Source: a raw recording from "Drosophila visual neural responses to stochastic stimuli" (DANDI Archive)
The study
The authors image neurons of the motion-detection circuit in the optic lobe of living fruit flies by two-photon microscopy during visual stimulation. They alter ion channel expression in single cell types to ask how input timing relates to the speed tuning of motion detection. Tm3 cells are excitatory medulla inputs to the direction-selective T4 cells.

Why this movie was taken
The collection samples responses of identified cell types in control and manipulated flies. This female carries RNAi against the potassium channel slowpoke in Tm3 (label Tm3_ArcLD_SloRNAi); other files show controls or cacophony RNAi. Single greyscale panel: fluorescence of the voltage indicator ArcLight in Tm3, which dims slightly on depolarisation (930 nm excitation). The clip is 59.69 s, 195 frames, about 0.31 s apart, each averaging 4 raw frames (raw 2521-3300 of 10060); times assume 13 Hz, as the file also says 3 Hz. Time 0 is the clip start. Stimulus content and times and the scale are not stored. Voltage signals may be too small to see, and averaging hides fast ones. Stripes or uniform flicker are probably stray stimulus light. Stored frames appear already motion-corrected, which can leave black margins and jumps; bleaching is uncorrected, contrast fixed, orientation uncertain.

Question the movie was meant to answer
How does the membrane voltage of Tm3 neurons respond over time to visual stimuli when slowpoke is targeted, compared with control flies?

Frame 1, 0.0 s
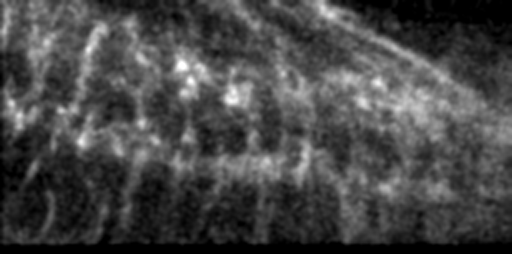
Tm3 neurons are seen in the optic lobe of a living fly, most likely where they cross the medulla, which is built from repeated columns that each serve one point in visual space. The membrane-bound ArcLight outlines their processes: roughly parallel neurites join two brighter bands, probably layers where Tm3 arbors branch and make synapses, and thin fibres continue past the lower band. The darker gaps are probably neuropil filled by unlabelled cells. Which band lies nearer the eye cannot be settled from this frame.

In other work, Tm3 receives input from L1 lamina neurons, depolarises when light increases, and excites T4 dendrites in the deepest medulla layer, where differently timed inputs help T4 detect motion direction. Slowpoke encodes a calcium-activated potassium channel, whose outward current helps repolarise membranes. Reducing it in Tm3 could enlarge, prolong or otherwise reshape the voltage response, shifting the timing T4 relies on; the recording tests that against controls.

For now, the labelled arbors are intact and unevenly bright, with several intense varicosities. That probably reflects indicator density and overlapping membrane more than voltage, because ArcLight reports potential only as a change, with dimming meaning depolarisation. This frame is therefore a reference, not evidence of rest or activity.

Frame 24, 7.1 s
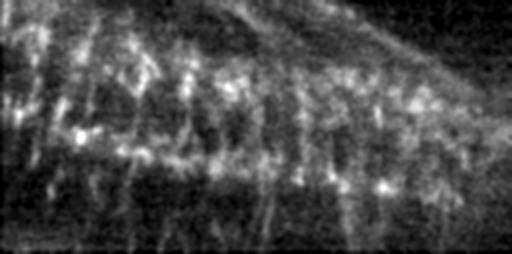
The brain has probably shifted in depth, so a different slice through the Tm3 population is now in view; this is not a voltage response. Apart from a one-frame blur at 5.2 s, probably a smaller nudge, the neurites keep the same shapes until 6.8 s. By 7.1 s a long oblique process has largely given way to shorter segments, while a forked arbor has sharpened in the upper band above a thin neurite descending toward the lower one. Voltage can dim or brighten ArcLight in a membrane, but cannot redraw a neuron's branches within about 0.3 s, and growth is far too slow. Body or muscle movement in the living fly could displace the brain, though refocusing is also possible.

The new slice supports the earlier layered reading: arbors spread in two bands, linked by thin neurites, with the lower band now resolved into discrete swellings, probably synaptic.

Before the shift, the upper-band arbors dim by about 6 to 9% at 2.8-3.1 s with their outlines unchanged, and recover by about 4 s. That is the direction of depolarisation and exceeds the usual flicker of about 3%, but one dip could also come from a fluctuation in light. Brightness across the shift cannot be compared as voltage.

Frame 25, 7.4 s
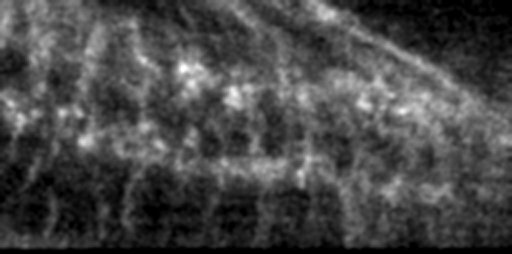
The brain springs back within about 0.3 s, so most of the Tm3 processes that were in focus before 7.1 s return, though still blurred. The forked arbor of the displaced slice has lost its fork and most of its stem, the long oblique neurite is back as a broad, diffuse streak, and the bright upper-band clusters regain the compact form they had in the first seconds. The swellings of the lower band, distinct at 7.1 s, merge into a more even strip. Several are dimmer, the direction expected for depolarisation, but voltage would change their brightness and leave their outlines in place.

The match to the first plane is close but not exact. The tissue may have swung past its resting depth or still be moving, and averaging raw frames during movement would blend depths.

The two arbor layers and the neurites joining them persist through the change, as expected if neighbouring Tm3 cells repeat one layered plan across columns. A quick push followed by an equally quick return fits muscle contraction or a postural adjustment by the fly, acting on elastic tissue, and no Tm3 response can be read across it.

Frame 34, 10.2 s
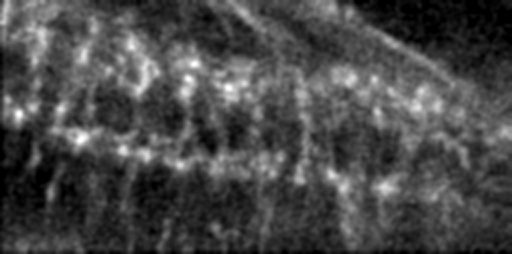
The brain finishes returning to its earlier depth, rests there for about a second and a half, then moves again. At 7.7 s the long oblique Tm3 process is still soft and the tissue lies on the opposite side of rest from the 7.1 s slice, so it probably overshot. By 8.0 s the process is back as a continuous beaded neurite, and from 8.3 s it keeps its shape through 9.8 s. By 10.2 s it has broken into short segments, while a curved, branched arbor brightens in the upper band and the lower band resolves into separate swellings, much as at 7.1 s.

Reappearance of the same neurite shows that the cells were displaced, not remodelled. Quick, reversible excursions about 3 s apart suggest a repeated movement by the fly, probably muscle contraction followed by elastic recoil, rather than slow drift or a single refocusing.

During the stable interval, no Tm3 process dims beyond frame-to-frame noise, so no depolarisation is evident by eye. The 10.2 s brightening cannot be read as hyperpolarisation, because different membrane is now in focus.

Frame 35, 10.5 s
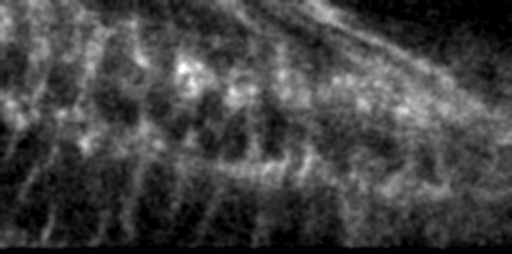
The brain is displaced again within about 0.3 s, probably recoiling from the 10.2 s excursion, so a different set of Tm3 membranes lies in focus. The curved arbor in the upper band loses most of its outline, while neighbouring neurites that were broken segments now run more continuously toward the lower band. Below that band, several fibres lengthen into slender oblique processes, and the band's separate swellings give way in places to a more even strip.

This resembles the change from 7.1 to 7.4 s and follows it by about 3 s, which supports a repeated, elastic movement by the fly. The long oblique neurite, however, is only a diffuse streak, so the tissue has not settled in its resting plane. It resembles the softened view at 7.7 s and has probably swung past rest.

Several lower-band swellings dim while a neighbouring upper-band cluster stays bright and becomes more compact. Depolarisation could dim ArcLight, but not reshape these outlines, so the frame gives no readable voltage response or evidence of a slowpoke effect.

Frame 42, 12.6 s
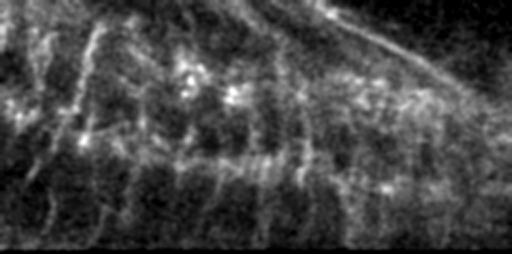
The brain has settled back to its resting depth, and the same Tm3 processes as before the 10.2 s excursion are in focus again. Most of the return is fast: the long oblique neurite is already continuous by 10.8 s and crisp by 11.1 s. It then keeps its shape through 12.6 s, including the small sideways step where it thins and continues past the lower band. The tissue approaches rest from the side opposite the 10.2 s slice, so the quick swing past rest followed by settling fits elastic recoil after a brief movement by the fly.

With the tissue steadier, an upper-band mass resolves into several puncta, probably separate Tm3 varicosities. A lower-band swelling brightens as it becomes compact, so refocusing explains it better than hyperpolarisation. From 11.1 s to 12.6 s, no process dims beyond the frame-to-frame flicker, so no depolarisation is visible; small or fast responses could still be hidden.

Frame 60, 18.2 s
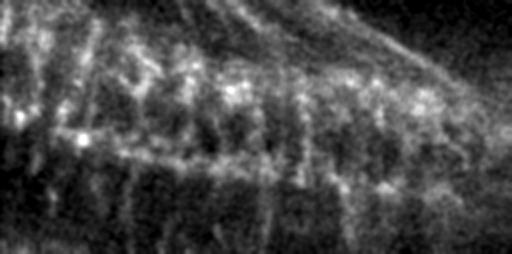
The Tm3 arbors dim together by about 5 to 6% from 12.9 to 13.8 s, the clearest sign in this interval of a possible depolarisation. The brain is at its resting depth and outlines do not change, so focus does not explain it. The dip affects the bright upper-band arbors, while the long oblique neurite dims little, and brightness is back by 14.2 s. It follows the similar dip near 3 s by about ten seconds, which raises the possibility of a repeating visual stimulus, although two dips are too few to establish a rhythm.

The brain then holds its depth until 17.5 s and is displaced again, most likely by another brief movement of the fly. By 18.2 s the oblique neurite has faded into segments while a forked arbor sharpens in the upper band, resembling the one at 7.1 s. This longer rest weakens my earlier idea of excursions about 3 s apart; irregular movement fits better.

The new slice also reveals a thin neurite running from near the upper band to a bright lower-band swelling, probably one Tm3 cell linking both layers. That swelling softens and elongates at 16.3 s and recovers by 17.2 s, so slight defocus is likelier than depolarisation. The 18.2 s brightening is not interpretable as voltage.

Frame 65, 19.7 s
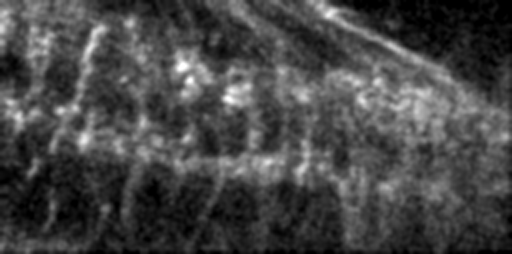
The brain springs back to its resting depth, apparently overshooting on the way. The displaced slice is still in view at 18.8 s, with the forked upper-band arbor and bright lower-band swelling present, but the hold is unsteady: at 18.5 s the long oblique Tm3 neurite partly returns before fading again. The push therefore lasts at least 0.6 s, perhaps as an uneven contraction or two in quick succession. By 19.1 s the fork has vanished, yet the oblique neurite is only a diffuse streak, and an upper-band cluster and an isolated punctum stand out that belong to neither the resting nor the displaced plane. The neurite partly re-forms at 19.4 s and is continuous at 19.7 s, sideways step included.

Recoil past rest would explain this sequence, although a second, opposite movement could too.

The lower-band swelling dims at 19.1 s but loses its outline as well, so this is loss of focus rather than readable depolarisation. No Tm3 voltage response can be drawn from this interval.

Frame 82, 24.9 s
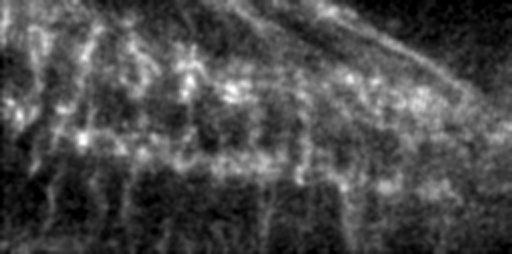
The Tm3 arbors dim again while the brain is at rest, reaching about 8% below their usual level at 23.1 s and recovering by 24.0 s. Outlines and depth do not change, and the dip comes about ten seconds after the one near 13 s and twenty after the one near 3 s. Three evenly spaced dips suggest depolarisation to a repeating visual stimulus, which the recording does not log. A change common to all the light reaching the detector remains possible.

The brain then begins another displacement that is only partial at 24.9 s. The long oblique Tm3 neurite stays continuous, sideways step included, through 24.6 s. By 24.9 s its middle has faded, yet its upper end, the step and the bright lower-band swelling remain, while a hooked, branched arbor sharpens beside it in the upper band. Some fibres beyond the lower band also fade as others come into focus.

Seeing parts of both familiar slices together suggests an intermediate depth, or a frame averaged during movement. It weakens my idea that the tissue is pushed to a similar depth each time. The arbor's faint outline was already visible during the rest, so it probably lies just outside the resting plane. Its brightening reflects focus rather than hyperpolarisation.

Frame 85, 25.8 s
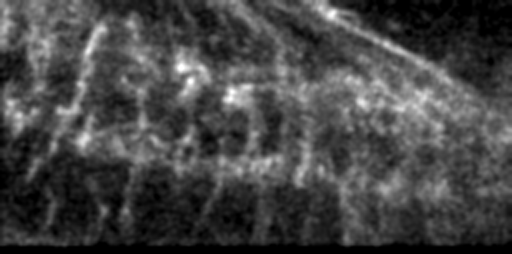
The brain completes its excursion and returns to its resting depth, so the whole movement lasts about a second. At 25.2 s the lower half of the long oblique Tm3 neurite breaks up, leaving a short bright segment near its step, while the neighbouring upper-band arbor shows a forked base. These are features of the displaced slice, but the view is also smeared and mixed with structures that belong past rest. The tissue was therefore probably swinging back during this averaged frame, and how far it had been pushed cannot be told.

At 25.5 s the neurite is broad and diffuse, the fork is gone and an upper-band cluster opens into a ring, matching neither the resting nor the displaced slice. By 25.8 s the neurite is crisp again, sideways step included. This repeats the 19.1 s sequence and fits recoil past rest, although blur during movement could contribute.

The lower-band swelling fades and stretches at 25.5 s, then regains its compact shape along with the neurite. Refocusing explains that better than depolarisation and recovery, so no Tm3 voltage response is readable here.

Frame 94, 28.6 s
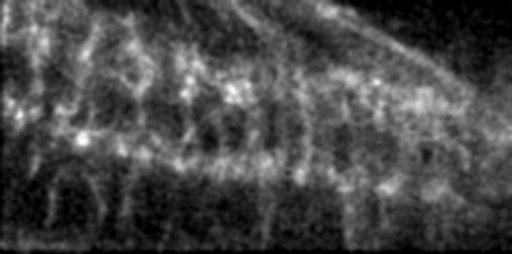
The brain rests for about 2.5 s, then is displaced again, probably by another brief movement of the fly. The long oblique Tm3 neurite stays recognisable through 28.3 s, though its lower part may already be weakening. By 28.6 s it has faded into pieces, while a looped, branched arbor sharpens in the upper band and the lower band resolves into separate swellings. Movement onsets now fall roughly 3 to 8 s apart, which supports irregular movement rather than a fixed rhythm.

The arbor sits atop a thin stem that was already partly visible during the rest, so both probably belong to one Tm3 cell crossing the focal plane at a slant. This supports the earlier idea that the arbor lies just outside the resting plane.

The bright lower-band swelling becomes more compact as it brightens, favouring focus over hyperpolarisation. The upper-band clusters flicker during the rest without lasting dimming, so no sustained depolarisation is evident by eye.

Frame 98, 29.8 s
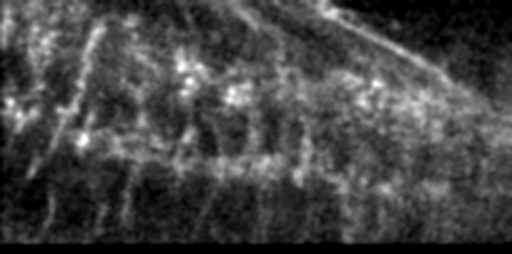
The brain recoils past its resting depth and then settles back more slowly, as a damped elastic tissue would after a brief push, probably from the fly's own muscles. By 28.9 s the looped upper-band arbor has lost its loop and most of its stem, and the long oblique Tm3 neurite is only partly re-formed. The neurite is continuous and crisp by 29.5 s, sideways step included, but the arbor's stem and forked base reconnect faintly only at 29.8 s. A small punctum near the lower band also stays sharp through 29.5 s before giving way to the slanted segment seen at 28.6 s. These ordered changes over about a second favour true overshoot over the motion blur I allowed for at 25.5 s.

The neighbouring upper-band cluster dims slightly by 29.8 s as it resolves into puncta, while the lower-band swelling brightens and compacts. Both fit refocusing, so no Tm3 depolarisation or slowpoke effect can be read here.

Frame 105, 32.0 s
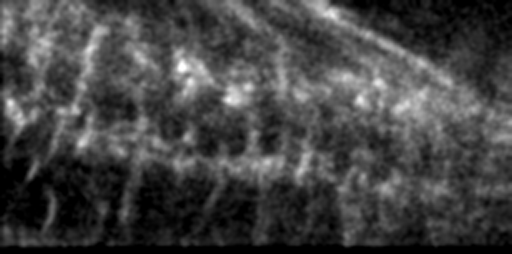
The brain rests for only about another second before being displaced again, then recoils, probably after another brief movement by the fly. The long oblique Tm3 neurite keeps its beads and sideways step through 30.8 s, but by 31.4 s it is a diffuse remnant while the neighbouring upper-band arbor sharpens into a branched loop above its stem. This onset comes less than 3 s after the last, so my 3 to 8 s range was slightly too narrow.

Recovery is quick but uneven. At 31.7 s the neurite's upper part is back, yet its step has split into two puncta and the segment beyond is broken; only at 32.0 s does it reconnect. Overshoot could explain this, with a slanted neurite leaving the focal plane at one end first.

The lower-band swelling stays compact through the displacement, then dims as it stretches into a slanted segment that persists at 32.0 s. The swelling has a similar slanted stalk during earlier rests, so this shape marks the return to the resting plane, and the dimming is not readable depolarisation.

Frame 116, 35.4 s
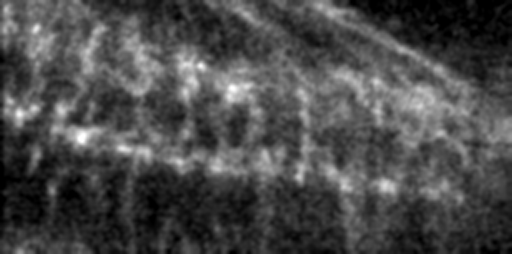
The Tm3 arbors are dimmer by about 5 to 8% from 32.3 to 33.5 s and recover by 33.8 s. Two parts of this dip must be set aside, because movement returned at 33.2 s, but at 32.3-32.9 s the neurites are crisp and the brain is at rest. It is the fourth dip spaced by roughly ten seconds, after those near 3, 13 and 23 s, which strengthens the case for depolarisation to a repeating stimulus.

The brain is interrupted by a small excursion and then a larger one, probably both caused by the fly's own movement. At 33.2 s the long oblique Tm3 neurite keeps its upper shaft but weakens near the sideways step, while the forked base and stem of the neighbouring arbor appear and the lower-band swelling becomes compact. The neurite is crisp again by 33.8 s and stays so through 35.1 s. By 35.4 s its lower half has faded and the arbor closes into a loop, so the tissue moves by graded amounts rather than always to one depth.

This slice shows the swelling extending sideways within the lower band, probably a Tm3 arbor spreading within its layer, and a thin neurite elsewhere now runs between both bands.

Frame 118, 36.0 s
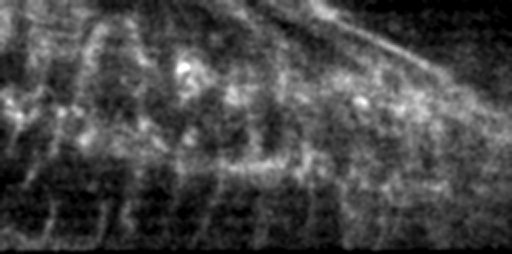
The brain is pushed further from rest at 35.7 s, then swings back through its resting depth and out the other side within about 0.3 s, as an elastic tissue would after the fly's probable muscle contraction ends. At 35.7 s the lower part of the long oblique Tm3 neurite runs into a thick bright segment instead of its sideways step, the neighbouring arbor has a sharp forked base, and the lower-band swelling is at its most compact, all marks of the displaced slice. The push therefore builds over at least two frames.

By 36.0 s the fork is gone, the neurite's upper shaft is broad and diffuse, an upper-band cluster opens into a ring and an isolated punctum appears, as at 19.1 and 25.5 s. The same third slice follows the displaced one each time, which favours overshoot, though a second, opposite movement remains possible.

The displaced slice also shows a thin neurite leaving an upper-band cluster and bending into the lower band, probably one Tm3 cell serving both layers.

The lower-band swelling dims while losing its compact shape, and the cluster brightens while being reshaped, so neither change is readable as voltage.

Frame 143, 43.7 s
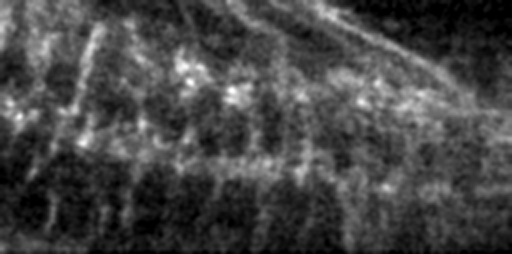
The Tm3 arbors dim together at 43.1 s, most likely a depolarisation across much of the labelled population. Upper-band arbors fall about 14% below their usual level within two frames, the lower band about 10%, and both are recovering by 43.7 s. The long oblique neurite falls only about 4%. Outlines and depth do not change, and a simple drop in excitation light should dim all membranes alike. This is the fifth dip in a series spaced by about ten seconds, so a repeating visual stimulus is the likeliest cause, although its content and timing are not recorded. The unequal response may mean that only some columns were driven, or that overlying out-of-focus fluorescence differs.

The brain itself is unusually quiet. It settles from its overshoot by 36.9 s and shows no large displacement through 43.7 s, probably the longest rest so far, which again favours irregular movement.

The rest is not perfect: the view blurs briefly at 39.1 s, and at 41.2 s the lower-band swelling and the fibres beyond it soften together and recover by 42.5 s, so slight defocus explains those changes. Streaking at one edge at 43.7 s probably comes from motion correction, not a new neurite.

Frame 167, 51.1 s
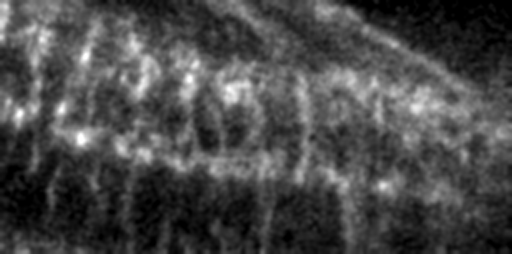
The brain stays near its resting depth until at least 48.3 s, then moves again, ending in a large displacement at 51.1 s, probably from the fly's own muscles. Up to then the Tm3 arbors recover from the 43.1 s dip and are 2 to 4% brighter than usual by 46.5-48.3 s, which could be a slow recovery or a mild hyperpolarisation.

At 48.6 s the long oblique Tm3 neurite is broad and diffuse and its sideways step splits into two puncta, yet no upper-band loop appears. That partly resembles the overshoot seen at 31.7 and 36.0 s, but the brain was still at rest one frame earlier. This may be a small movement in the opposite direction, or an excursion too brief for one averaged frame. The neurite is crisp again by 49.8 s.

By 51.1 s it is reduced to separate bright segments, a hooked arbor sharpens beside it, and the lower-band swelling becomes compact with sideways extensions. Several thin neurites now span both bands at once, a clear view of neighbouring Tm3 cells repeating the same two-layer plan.

The neurite's dimming at 48.6 s comes with lost outline, so defocus explains it better than depolarisation.

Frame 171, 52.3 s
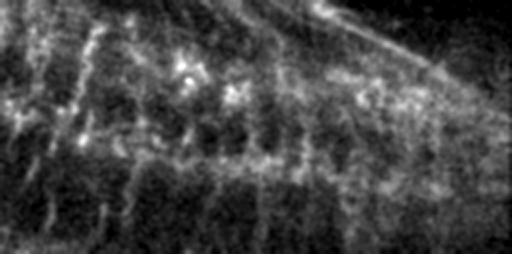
The brain recoils past its resting depth within about 0.3 s, then settles over roughly another 0.6 s, as damped elastic tissue would after the fly's probable muscle contraction ends. At 51.4 s the hooked upper-band arbor has gone, while the long oblique Tm3 neurite is broad and diffuse and its sideways step is split into two puncta. The 48.6 s frame looked similar but lay closer to rest and followed no visible displacement, so that event could be either a small opposite movement or a very brief push and recoil.

As the tissue settles, the neurite sharpens and a short bridge links the two puncta at 51.7 s, with the thinner process continuing from there. The step is probably a short lateral segment bearing two varicosities, although two overlapping Tm3 neurites could look the same.

The lower-band swelling dims and blurs at 51.4 s, then returns as a compact spot with a slanted tail. Focus explains this better than depolarisation and recovery, so no voltage response is readable.

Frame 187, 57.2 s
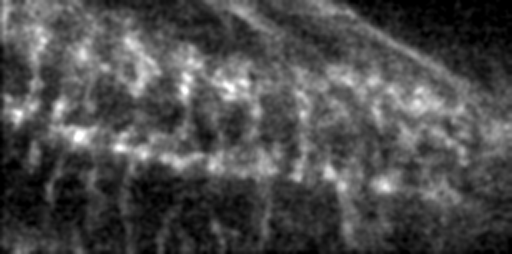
The Tm3 arbors dim once more at rest, by about 6 to 7% in the upper band from 52.9 to 53.5 s, recovering from 53.8 s. This sixth dip keeps the spacing of about ten seconds, as expected for depolarisation to a repeating stimulus. The long oblique neurite dims by about 4%, less clearly above its own flicker. No outline changes during the dip.

The brain rests for more than four seconds, through 56.9 s, then is displaced again, probably by another movement of the fly. By 57.2 s the oblique neurite's shaft has almost vanished, whereas at 51.1 s bright segments remained. The tissue may therefore have moved further this time, in keeping with graded displacements.

During the rest, the bridge between the neurite's two puncta appears more than once, clearest at 53.8 s. This favours one process with a short lateral segment, though overlapping cells remain possible.

The displaced slice cuts the lower band as a nearly continuous chain of swellings, with the brightest extending sideways. Neighbouring Tm3 arbors probably meet or overlap within this layer, beneath branched upper-band arbors. The chain's brightening comes with new outlines, so it reflects focus rather than hyperpolarisation.

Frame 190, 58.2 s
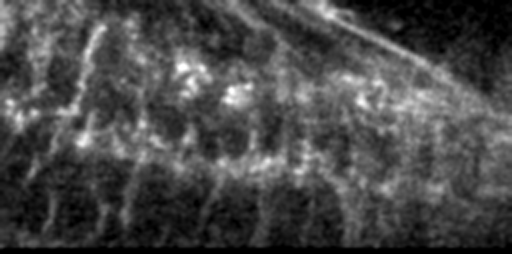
The brain recoils past its resting depth and settles again over roughly a second, as damped elastic tissue would once the fly's probable muscle contraction ends. By 57.5 s the looped upper-band arbor and the chain of swellings are lost, while the long oblique Tm3 neurite is a diffuse streak above two separate puncta. The shaft sharpens gradually through 57.8 s and is crisp at 58.2 s. The course matches that after 51.1 s, so a possibly larger push did not visibly slow recovery.

At 58.2 s a bright bridge joins the puncta to the shaft, strengthening the single-cell reading. The thinner process now seems to leave beneath the bridge, so my "step" may partly be a short side branch bearing varicosities.

Lower-band swellings dim widely at 57.5 s, the direction expected for depolarisation, but they lose their outlines too, and the brightest returns compact on a short stalk. Focus explains this better, so no voltage response is readable.

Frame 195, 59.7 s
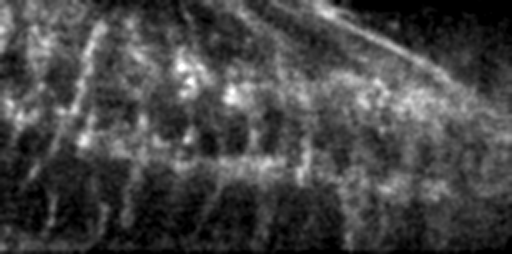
The brain rests near its usual depth for the last 1.5 s, so this stretch allows a check for voltage with little movement. The long oblique Tm3 neurite keeps its beads from 58.2 to 59.7 s, and the lower-band swelling keeps its short stalk. That swelling is brighter at 58.8 and 59.4 s than at 59.1 and 59.7 s, but this alternation is no larger than the usual flicker, and the upper-band clusters show no lasting dimming. No sustained Tm3 depolarisation is visible by eye.

The bridge between the neurite's two puncta, bright at 58.2 s, is weaker or broken in several later frames, so it is probably a thin segment near the limit of focus and signal. The thinner process still leaves beneath it, close to the shaft's own line, which fits a continuing neurite with a short side varicosity, though overlapping cells remain possible.

Whether slowpoke loss reshapes Tm3 timing needs stimulus-aligned traces, averaged over many responses and compared with controls.

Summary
Tm3 neurons carry brightness signals through the medulla. In other work, L1 input from several columns reaches each Tm3 (PMC4496578), its voltage follows luminance (PMC8891015), and it excites T4 dendrites, where differently timed inputs support motion detection. Slowpoke potassium current helps repolarise membranes, so losing it could reshape that timing.

Here, Tm3 processes form two bright bands joined by thin neurites, probably repeated columnar arbors in two layers, with fibres continuing past the lower band. The arrangement persists from 0.0 to 59.7 s, so no lasting remodelling is evident.

Two things change. The arbors dim together for about a second near 3.1, 13.2, 23.1, 32.3, 43.1 and 53.2 s, once every ten seconds, with outlines unchanged; this is probably depolarisation to a repeating stimulus. Separately, the brain is displaced, probably by the fly's own muscles, bringing other Tm3 membrane into focus at about 7.1, 10.2, 17.8-18.8, 24.9-25.2, 28.6, 31.4, 35.4-35.7, 51.1 and 57.2 s, with smaller movements at 5.2, 33.2 and 48.6 s. It returns within about a second, usually overshooting first. The longest quiet stretch runs from about 37 to 48 s.

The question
This movie answers only part of the question: it probably contains a Tm3 voltage response, but cannot show what slowpoke RNAi does to it. Averaged over six cycles at resting depth, the upper-band arbors dim by about 7% and the lower band by about 6%. The dip develops over roughly a second, reaches its lowest point near 3 s into each ten-second cycle of this clip, and mostly recovers within another second; brightness then creeps 2 to 3% above its usual level by 6 to 9 s. The long oblique neurite dims by only about 2%. Focus does not change during the dips, and the unequal size argues against a simple drop in laser power or a uniform change in stray light. Stimulus times are absent, so latency and the assignment to light increases are unknown, and frames of 0.31 s hide fast kinetics. One control clip and one cacophony RNAi clip show no comparable ten-second dip, but their stimuli may have differed, so that is not evidence of a slowpoke effect. The larger brightness changes at 18.2, 28.6, 51.1 and 57.2 s come with new outlines and reflect focus. An answer needs motion-screened, stimulus-aligned traces from many control and RNAi flies.

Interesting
1. The dips recur every ten seconds but differ across the field, strong in the central and far upper-band arbors and weak in the oblique neurite and its neighbours. Columns looking away from the stimulus, less responsive processes or different background fluorescence could explain this. I am confident of the rhythm, moderately confident that it is voltage and unsure of the cause of the differences. The stimulus log, plus a voltage-insensitive membrane marker, would test it.

2. The brain moves repeatedly and irregularly, then recoils. The onsets are spread through the ten-second cycle, with no clear link to the dips, so spontaneous head or feeding movements fit better than a stimulus-driven one. I am confident of the displacement, fairly confident of overshoot and unsure of the cause. Filming the proboscis and legs and imaging rapid volumes would test this.

3. The long oblique neurite bears a lateral offset with two puncta and an intermittent bridge (51.7, 53.8, 58.2 s). This could be a short Tm3 side branch with varicosities, perhaps reaching a neighbouring column, or two overlapping cells. Confidence is low to moderate. Sparse labelling with a presynaptic marker, or comparison with connectome reconstructions, would decide.

